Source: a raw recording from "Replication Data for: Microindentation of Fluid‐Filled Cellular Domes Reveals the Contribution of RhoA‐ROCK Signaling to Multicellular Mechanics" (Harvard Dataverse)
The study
The authors use cell monolayers that form fluid-filled domes, places where the sheet lifts off the dish, and indent them with a micro-tensiometer to test what RhoA-ROCK signalling does in multicellular mechanics. Cell type and species are not stated; a lab sheet suggests iPSC-derived choroid-plexus-like epithelium.

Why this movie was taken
It belongs to a permeability assay with 4 kDa dextran, in which nine fields were each recorded twice at '0hr' and twice at '2hr' of Rho activation, with no untreated time-matched control. This is field 1, third of four recordings, labelled '2hr' and begun 160 min after the first baseline began. The drug is probably Rho Activator II (from a folder name); dose and the times of drug and dextran addition are not recorded. Live monolayer, top view, one panel. Grey is 488 nm-excited fluorescence, inferred to be dextran; darker areas then have less dye in the optical section. There is no cell label, domes are not annotated, and the bright specks are unidentified. One confocal plane, 4x/0.2 NA, 3.04 µm/pixel, field 3.1 mm wide; 7 frames, 86 s apart, 0 to 518 s; no stimulus recorded during the movie. Contrast is fixed within the movie, with the brightest specks clipped, and cannot be compared between movies.

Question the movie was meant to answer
Does the distribution or brightness of the dye across the monolayer change during these minutes at nominal 2 h of Rho activator, and if so, where?

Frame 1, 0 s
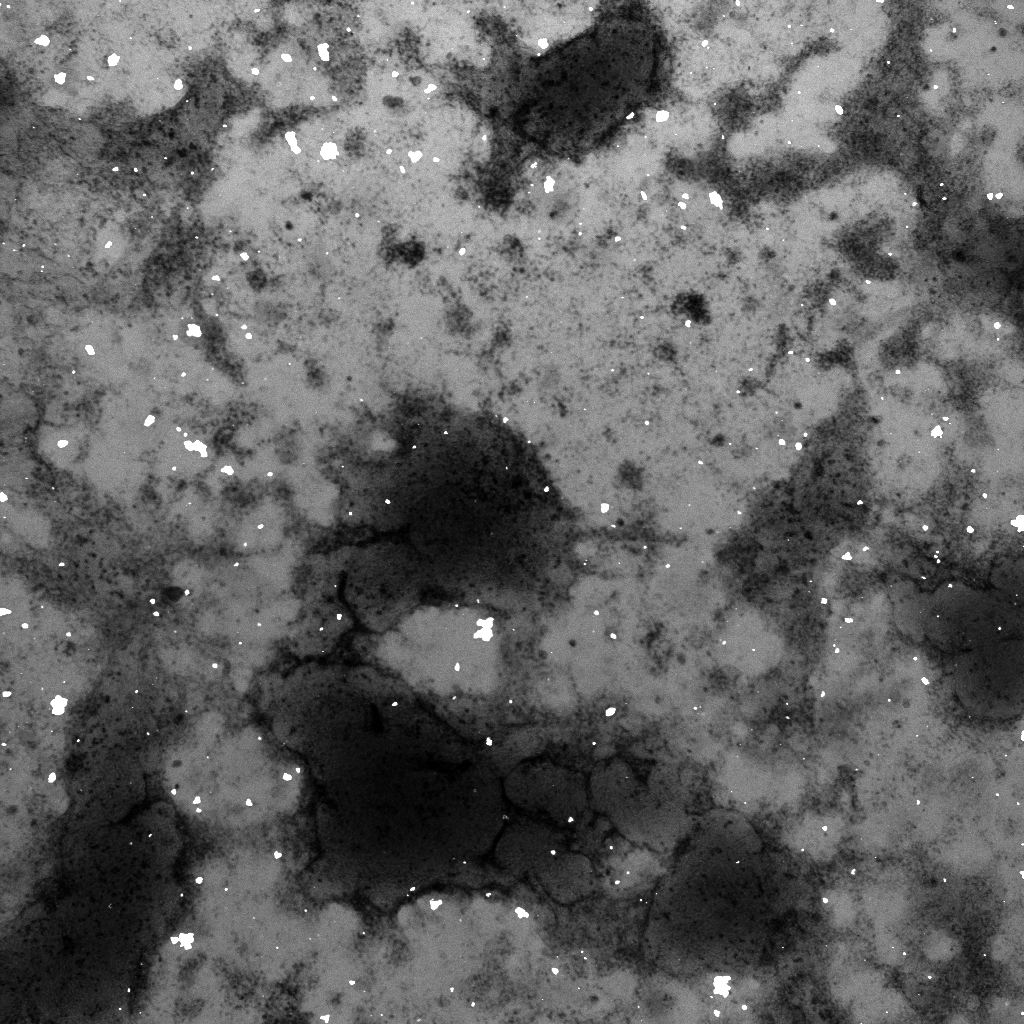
An epithelial sheet, possibly choroid-plexus-like, separates the medium above from fluid beneath. In other dome-forming epithelia, cells pump ions basally, water follows, and tight junctions retain the fluid until pressure lifts the sheet off the dish. Choroid plexus normally drives its secretion with sodium pumps on the apical side (PMC5508927), so if these cells are of that kind, which pumps fill a dome is an open question. RhoA activates ROCK, which raises myosin II contractility. That could stiffen the sheet, squeeze the domes or strain the junctions enough to open a paracellular leak. The 4 kDa dextran tests that barrier, since dye reaching a dome's fluid should brighten it.

At nominally 2 h of Rho activation, the dye is strongly uneven. Bright, dye-rich fluid fills much of the optical section, while the speckled darker bands between are probably cells displacing it. Several smooth, dark, rounded territories, the largest several hundred micrometres across, hold much less signal and are candidate domes still excluding dextran. Thick tissue could also look dark, but a cluster of smaller compartments beside the largest territory has interiors brighter than their thin dark borders, as expected of fluid enclosed by cell walls or folds. That intermediate signal could be dye that has leaked in, or out-of-focus light from dye above, because this low-NA section is thick. One frame cannot separate these.

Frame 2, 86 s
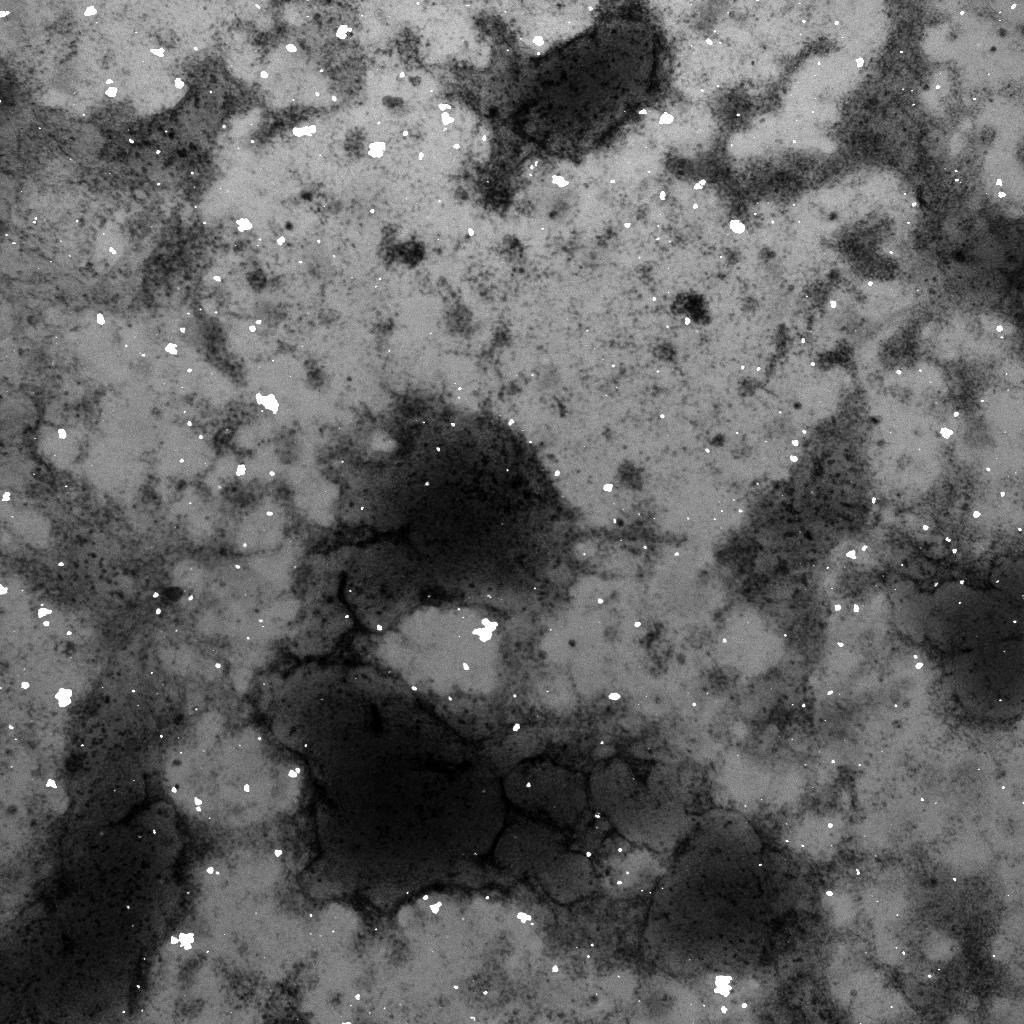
The sheet holds its arrangement over these 86 s. The large dark territories keep their outlines and show no clear filling, and the small walled compartments keep their intermediate signal, so there is no visible leak, collapse or contraction at about 3 µm per pixel. After some two hours of RhoA activation, any rise in myosin tension may already have reached a steady level.

A 4 kDa dextran probably diffuses over 100 µm through open fluid in this time, so the persistent sharp edges argue against freely mixing pools. Either a cell barrier slows exchange or tissue displaces dye there; slow leak, or leak already balanced, remains possible.

The bright specks do move. Many in the upper left shift by tens of micrometres or more, while several large ones lower down barely move. The mobile ones are therefore probably loose particles, perhaps dye aggregates or debris, carried by fluid above the cells, and their movement says nothing about permeability.

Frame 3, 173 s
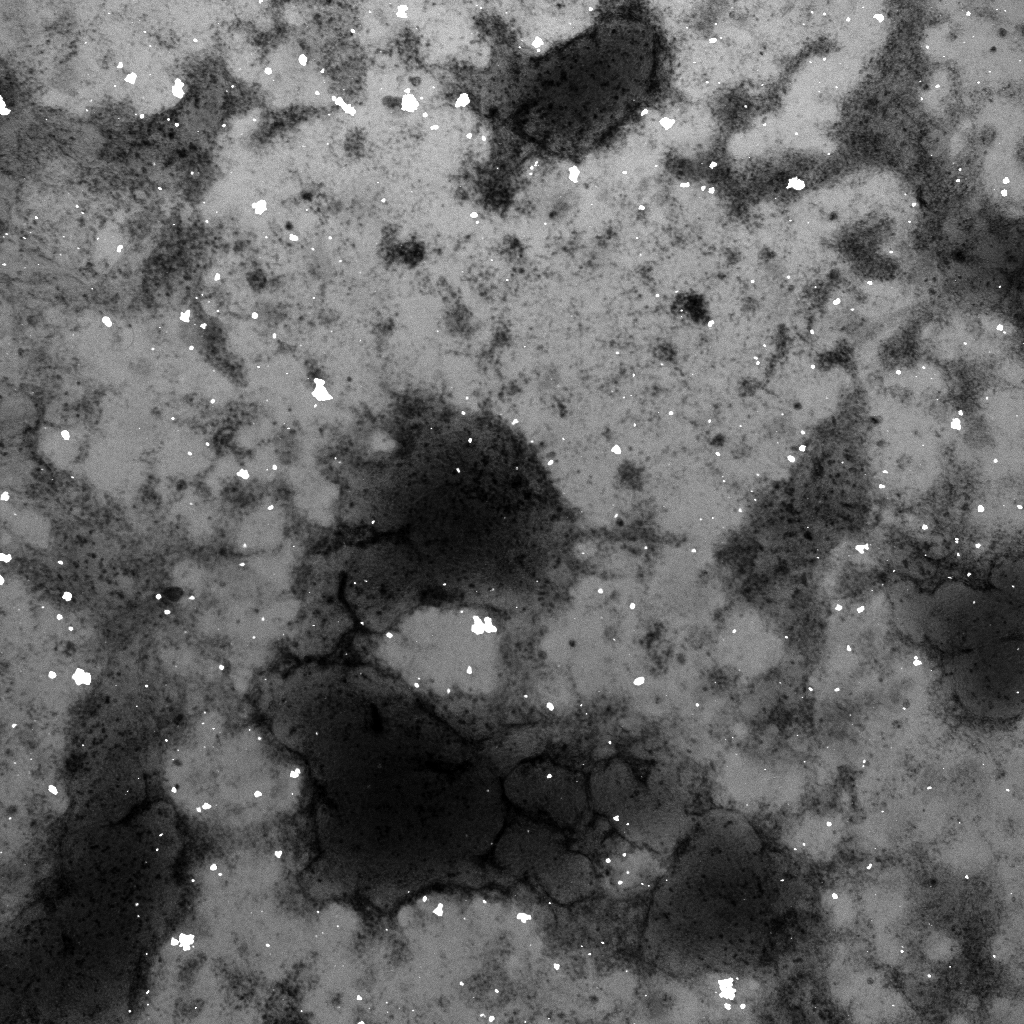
The sheet's large-scale barrier pattern still holds. The large dark territories keep their outlines, and the dye-rich fluid around them neither brightens nor dims appreciably. Since the start, the upper and central territories have gained only about 2-3% of their own faint signal relative to that fluid, too little so far to call filling. That makes a rapid leak or dome collapse unlikely, but not a slow leak or one already at balance.

The small walled compartments beside the largest territory are equally steady. Their walls and inner folds keep their course and their interiors hold the same intermediate signal, so none of them is deflating, folding or visibly leaking on this time scale. Whatever pressure or tissue thickness supports them is therefore balanced, even if RhoA has raised myosin tension.

Above the cells, fluid is probably flowing: several large particles in the upper half moved about 150-200 µm in roughly the same direction, too far and too coherently for Brownian motion. The dark pattern stays put meanwhile, so it is fixed to the tissue, though that does not reveal whether dextran crosses the junctions.

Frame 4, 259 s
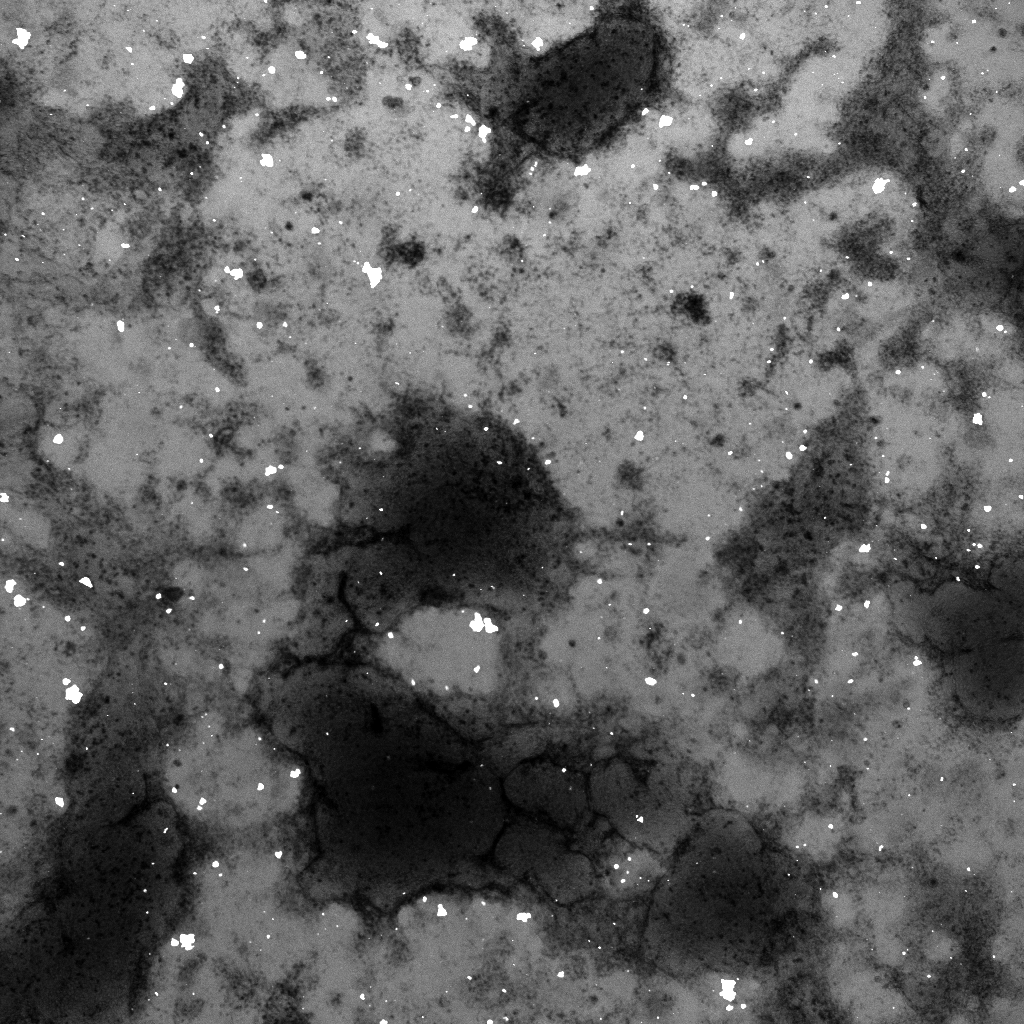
The epithelium still holds its dye pattern four minutes in. The large dark territories keep the same outlines, and the branching dark folds between them keep their course, so neither a fast leak nor contraction is visible. If RhoA-driven myosin tension is raised, the sheet is probably bearing it steadily, though without a control this stability cannot be credited to the drug.

Open fluid and tissue both dim by about 2-3% in this frame. A loss shared in proportion by every compartment is more likely a dip in illumination or detection than dye leaving the fluid; relative to the fluid, the dark territories are unchanged over this interval. The small walled compartments also keep their walls and their intermediate signal.

Fluid above the cells keeps moving. Several large particles in the upper half travelled roughly 130-260 µm, and one possibly nearly 400 µm, while big ones near the lower edge hardly moved and are probably stuck. Tissue beneath a departed particle looks unaltered. With fluid stirring above, the persistent dark regions must be maintained by the tissue, through exclusion by a barrier or simple displacement of dye.

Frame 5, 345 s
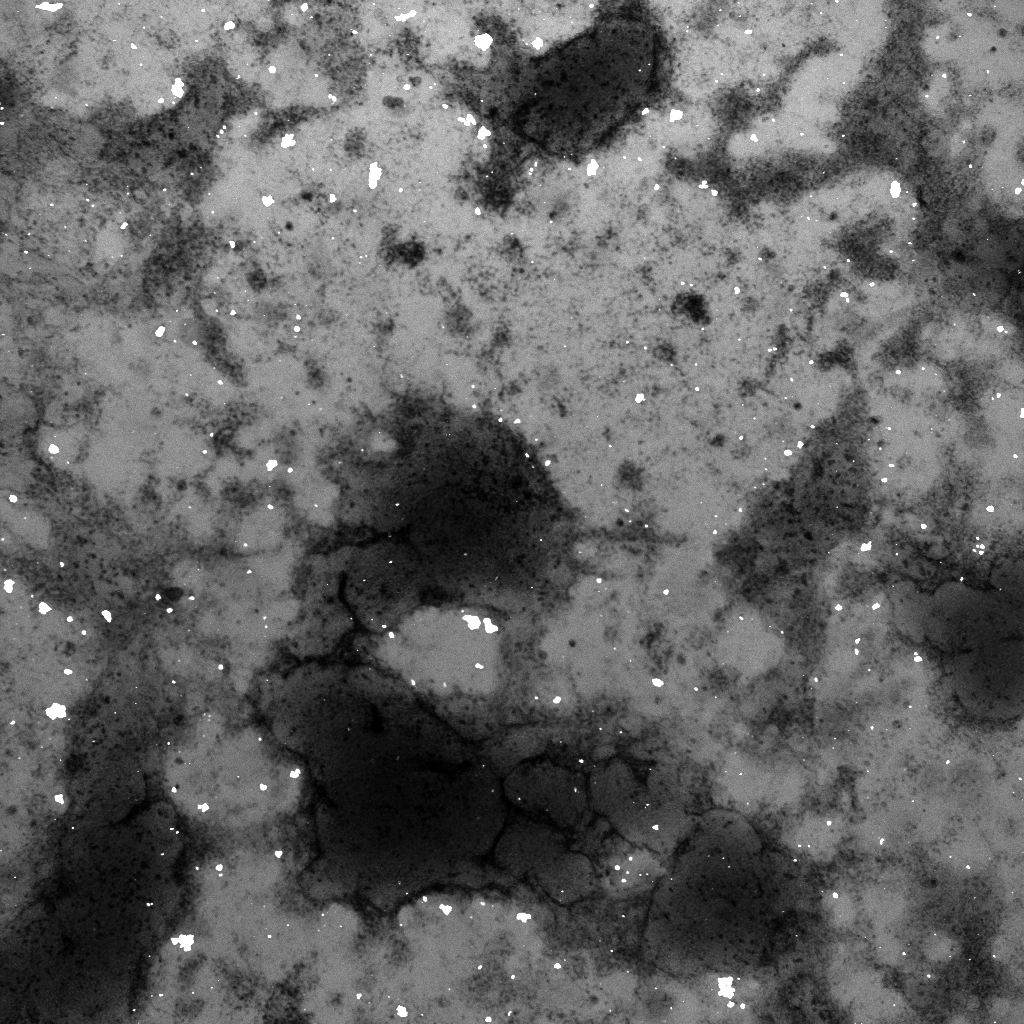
The epithelium keeps the outlines of its dye pattern nearly six minutes into the recording, but two dark territories are slowly brightening inside. Relative to the surrounding fluid, the central territory has gained about 4% of its own faint signal since the start and the upper one about 3%, too little to see by eye and under 2% of the fluid's brightness. This could be slow dextran entry, a dome flattening so that more dye lies above it, or slight focus drift. The small walled compartments have stayed within about 1-2%, so the rise is not uniform across enclosed spaces.

Freely diffusing 4 kDa dextran would probably have covered about 300 µm by now, roughly half the width of the largest territory, so an interior open to the bright fluid should have filled far more. Tissue therefore holds the boundary, though this still cannot tell a fluid-filled dome from cells displacing dye. The dye-rich pocket between two territories stays bright, probably because it is open to the medium above. Branching folds do not visibly shorten.

Fluid motion above the cells now looks uneven. Several large particles near the upper edge drifted only about 30-50 µm, while others, if matched correctly, moved over 100 µm, and neighbours on the left diverged.

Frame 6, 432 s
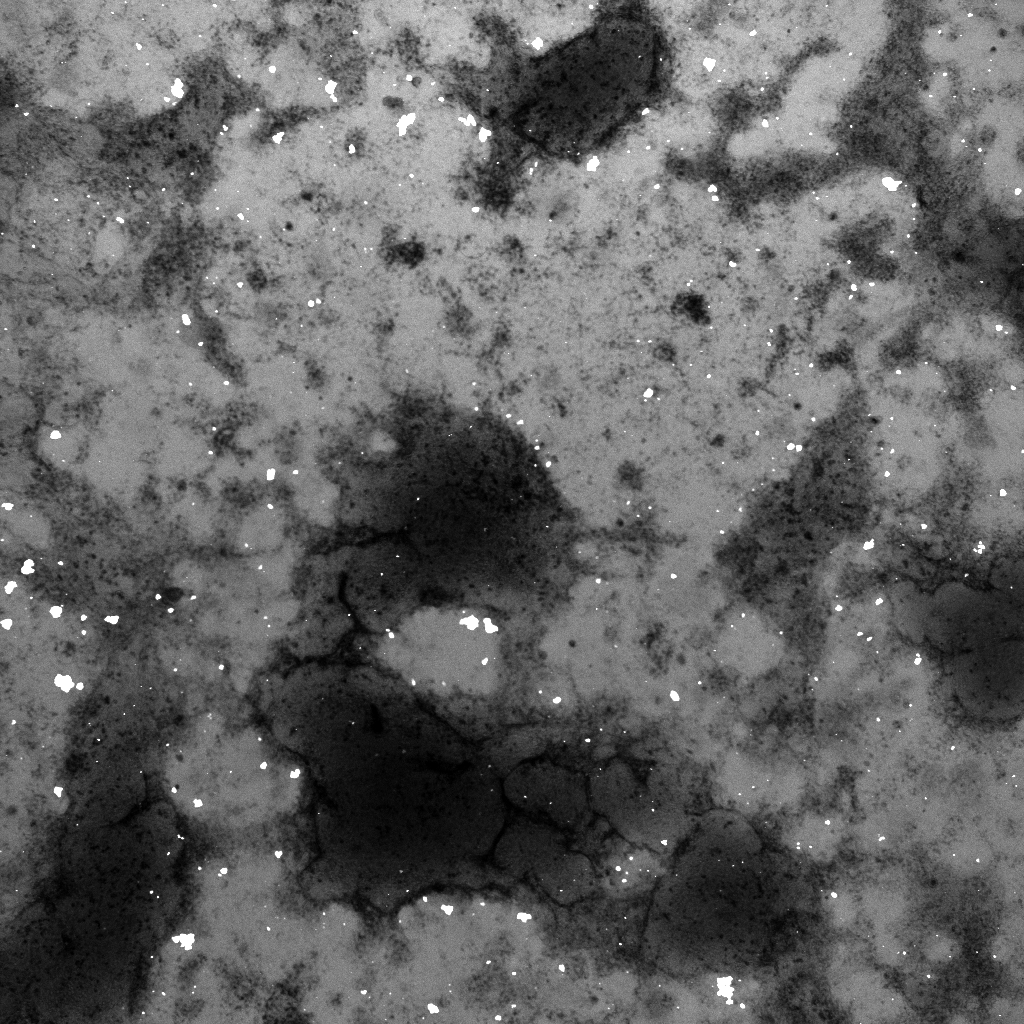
The epithelium holds its outlines while the slow rise inside two dark territories continues. Relative to the surrounding fluid, the central territory is now about 6% and the upper one about 4% above their starting signal, still a small fraction of the fluid's brightness. A steady creep with fixed edges fits slow dye entry or a slightly lowering dome better than a rupture, but focus drift could contribute. The small walled compartments have not followed and differ from the start by about 1% or less, so any exchange varies from one enclosed space to the next. The branching folds keep their course and do not shorten.

Fluid above the sheet has sped up again near the top, where several large particles, if matched correctly, moved about 180-200 µm in a shared direction. The slow drift there in the last interval was therefore probably a lull in an unsteady current, perhaps thermal or left over from handling.

Other particles resist this flow. Several beside the upper dark territory scarcely moved, and a trio around a small dark body on the left kept its arrangement while large particles nearby shifted by tens of micrometres. These are probably adhering to cells or mucus-like material, so speck accumulation should not be read as dextran crossing the sheet.

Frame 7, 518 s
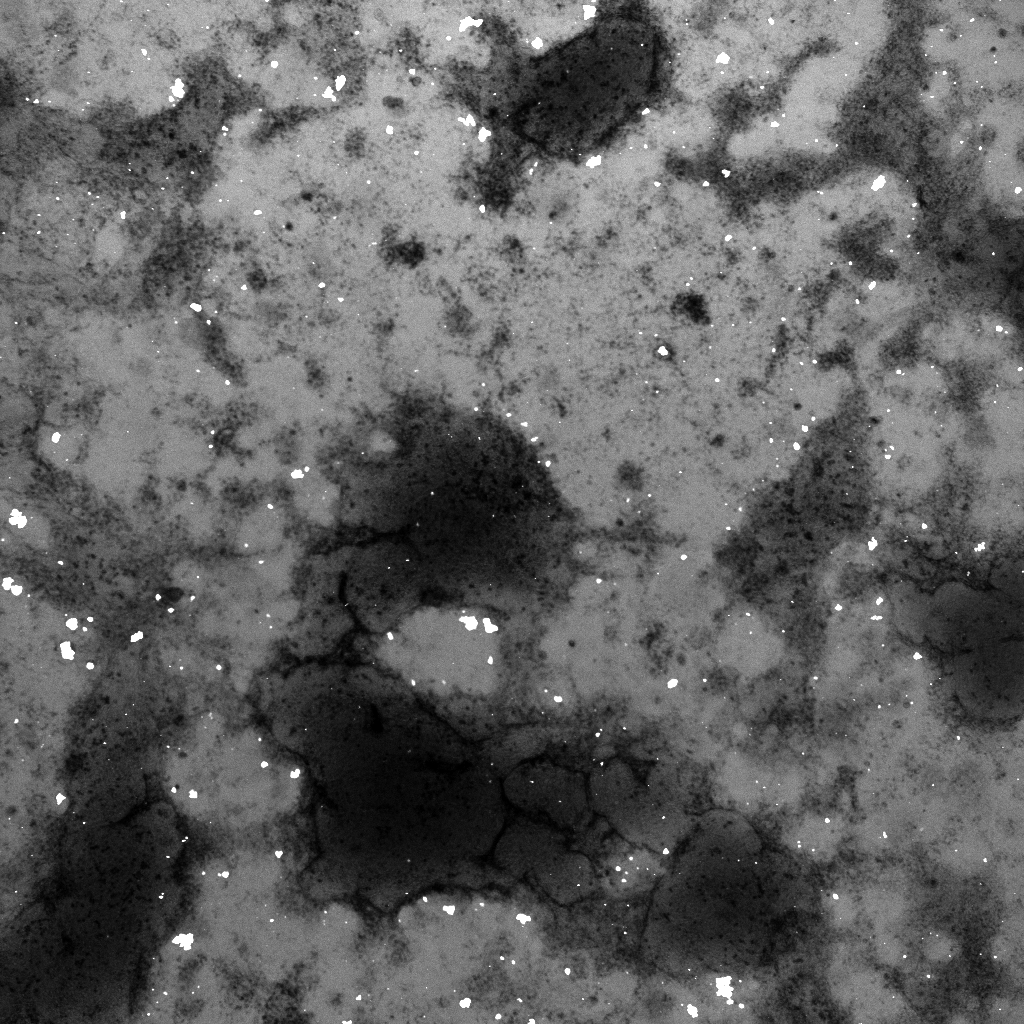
The epithelium ends the recording with the outlines it began with, but not quite the same dye distribution. The large territories, the dye-rich pocket, the branching folds and the small walled compartments keep their edges, with no deflation or shortening. Inside the territories, however, the signal has crept up relative to the surrounding fluid, by about 7% in the central one, 5% in the upper one and 2-4% elsewhere, while the small compartments changed by less than 1%. The largest gains equal only about 1.5% of the fluid's brightness. Slow dextran entry, gradual flattening of domes or slight focus drift could each produce this. Whether RhoA-ROCK tension loosened junctions would need an untreated time-matched control, while a depth series could separate slow filling from a height change and sealed domes from thick tissue.

Fluid above the sheet still moves, but not as one stream. Several large particles on the left, if matched correctly, shifted about 60-150 µm in differing directions, and one near the upper right drifted only some 40 µm the opposite way from its neighbour. The trio by the small dark body and the pair in the dye-rich pocket stayed put, consistent with adhesion to tissue.

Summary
The epithelium probably separates medium above from fluid beneath. In other dome-forming sheets, ion pumping draws in water and tight junctions hold the pressure. RhoA-ROCK raises myosin contractility, which could stiffen domes or open junctions. Here, if grey reports 4 kDa dextran, dye-rich fluid surrounded smooth dark territories that either exclude dye as sealed domes or displace it as thick tissue. From 0 to 518 s these territories kept their outlines, dark folds did not visibly shorten and the small walled compartments stayed unchanged. Inside the territories, though, signal rose slowly relative to the fluid, by about 7% in the central one, 5% in the upper one and 2-4% elsewhere. Loose particles drifted unevenly above the sheet, fastest near the top at 86-173, 173-259 and 345-432 s, while others stayed attached. Sharp dye boundaries persisting through this stirring suggest that the tissue maintains them. RhoA activity and tension were not measured, so neither the stability nor the slow rise can be credited to the drug.

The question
Yes, slightly, and locally. Once whole-field flicker of 2-3% is removed, the dark territories brighten while open fluid and the small compartments hold steady; the largest gains are about 1.5% of the fluid's brightness, invisible by eye. Slow dextran entry, domes flattening under more dye, or slight focus drift could explain this. Rapid filling of large open pools is excluded. Moving bright specks are particles and do not show permeability. The same territories and compartments are recognisable in this field's earlier baseline recording, so they were not created by the nominal treatment. Dark territories in two other fields also brightened before it, by about 2-5% per 500 s against 2-8% here. Whether Rho activation altered permeability therefore cannot be decided without an untreated time-matched control.

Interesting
First, the central and upper territories brighten while the walled compartments, already intermediate in signal, change by less than 1%. The large territories could be domes leaking slowly or losing height, and the compartments small domes at balance or shallow folds with dye above them. Confidence is high in the difference and low in its cause. A depth series with a membrane label and focus lock, then bleaching one territory and one compartment and timing recovery, would test this.

Second, large particles came to rest beside the upper dark territory between 173 and 259 s and remained through 518 s. Cells or mucus-like material there may capture them, or flow may stall at a raised edge. Confidence is moderate. Inert beads, gentle washing and a mucin stain would help.

Third, the currents are unsteady and locally divergent. Convection or handling is likely; motile cilia, known on choroid plexus, are a speculative alternative. Confidence is high in the motion and low in its cause. Fast imaging, cilia staining and bead tracking over cell-free dishes at matched temperature would separate these.

